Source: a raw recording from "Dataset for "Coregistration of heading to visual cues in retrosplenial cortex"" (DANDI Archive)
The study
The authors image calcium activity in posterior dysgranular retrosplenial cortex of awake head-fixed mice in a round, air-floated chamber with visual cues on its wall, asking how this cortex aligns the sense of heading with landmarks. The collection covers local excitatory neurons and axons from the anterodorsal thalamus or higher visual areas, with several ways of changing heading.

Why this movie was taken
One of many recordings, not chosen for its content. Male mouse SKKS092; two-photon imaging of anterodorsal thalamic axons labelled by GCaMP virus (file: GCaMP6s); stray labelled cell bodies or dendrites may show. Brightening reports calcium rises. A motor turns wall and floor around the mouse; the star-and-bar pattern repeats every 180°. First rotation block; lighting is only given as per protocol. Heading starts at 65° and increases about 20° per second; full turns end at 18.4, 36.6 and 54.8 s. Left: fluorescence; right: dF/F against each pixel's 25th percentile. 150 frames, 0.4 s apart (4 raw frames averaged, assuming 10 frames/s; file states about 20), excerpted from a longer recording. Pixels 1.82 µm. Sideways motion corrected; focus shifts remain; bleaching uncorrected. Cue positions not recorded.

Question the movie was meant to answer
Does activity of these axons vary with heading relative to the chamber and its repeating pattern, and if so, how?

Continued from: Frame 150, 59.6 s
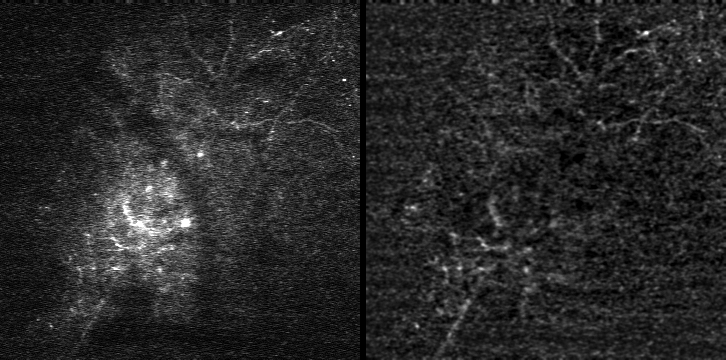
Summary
Anterodorsal thalamic axons bring head-direction signals to retrosplenial cortex, where landmark inputs can help anchor them. In freely moving rodents, each cell fires around one preferred heading. Here the chamber turned around a fixed head, leaving visual cues, and perhaps stepping on the moving floor, to do the updating.

Activity was sparse and shifting at first. A wavy fibre and its straight neighbour were active at 0.0 s and again at 17.6-19.6 s, with other fibres rising in turn between them. From 20.4 s, branching arbors held calcium for seconds, first beside the patch, then in the forked process and beaded fibre from 28.4 s. A crossing process and a looping fibre appeared beside these at 31.6 s and stayed bright to about 39 s, while the fork and beaded fibre faded near 33 s, returned at 40.0 s with the opening pair at 41.2 s, fell silent with it by 44.0 s and rose again from about 46 s. A wider network spread at 48.8-50.8 s and collapsed by 52.0 s. A sparser return followed from 54.4 s. Many fades fit firing that ended and GCaMP6s decaying, but tissue moving in depth also exposed and hid branches.

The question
Partly, and weakly. Individual fibres recur, but not at a consistent heading. The opening pair was active near 65° and 60° on the first two passes, was dark there on the next two, and fired near 166° on the third turn. The fork and beaded fibre were active over much the same range, about 260° to 345°, on the second and third turns, but were silent there on the first and had an extra bout near 143°. The branching spreads near 310-350° used different branches each time, so they are not recurrence of one arbor.

A short midfield fibre and puncta in the patch's core come closest to following the repeating view. They peaked near 266-274°, 80-88° and 270-278° (28.4-28.8, 37.2-37.6 and 46.8-47.2 s), and the fibre also near 151° and 341° on the first turn. They missed most other half-turns, and the midfield's resting texture partly recurs with them, so a returning focal plane is a rival explanation.

Neither stable single-heading tuning nor view-following is established. Across the whole field, neither the pattern of activity nor the resting texture became distinctly more similar one full turn apart, so movement locked to rotation is not evident either. Three turns, one rotation speed and changing focus cannot separate heading from time or arousal.

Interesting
1. The opening pair switches from about 60-65° to about 166°. Head-direction populations can drift relative to the world when visual cues are removed (PMC10060160), but a shared drift would move all axons together, and the fork and beaded fibre return near 270° both before and after the pair's shift. The match of the pair is secure; drift is a guess and this counts against a simple version of it. Decoding many axons together, with lights on and off, would show whether preferences shift as one.

2. The fork and beaded fibre stay active across much of a turn, and many fibres fall silent together near 44.0 and 52.0 s. Arousal or movement may change overall drive. I am moderately sure of the shared fading but unsure of its cause. Pupil and running records, with a calcium-independent second label to track depth, would test this.

3. The branching arbors with thick trunks beside the patch (20.4-24.8 s, and a different one at 57.2 s) may be stray local dendrites, which would mix cortical and thalamic signals. This matters because some retrosplenial neurons fire in two opposite directions in environments with twofold symmetry (PMC9761682). Confidence is low. Tracing an arbor through a depth stack to a soma, or using an axon-targeted GCaMP, would settle it.

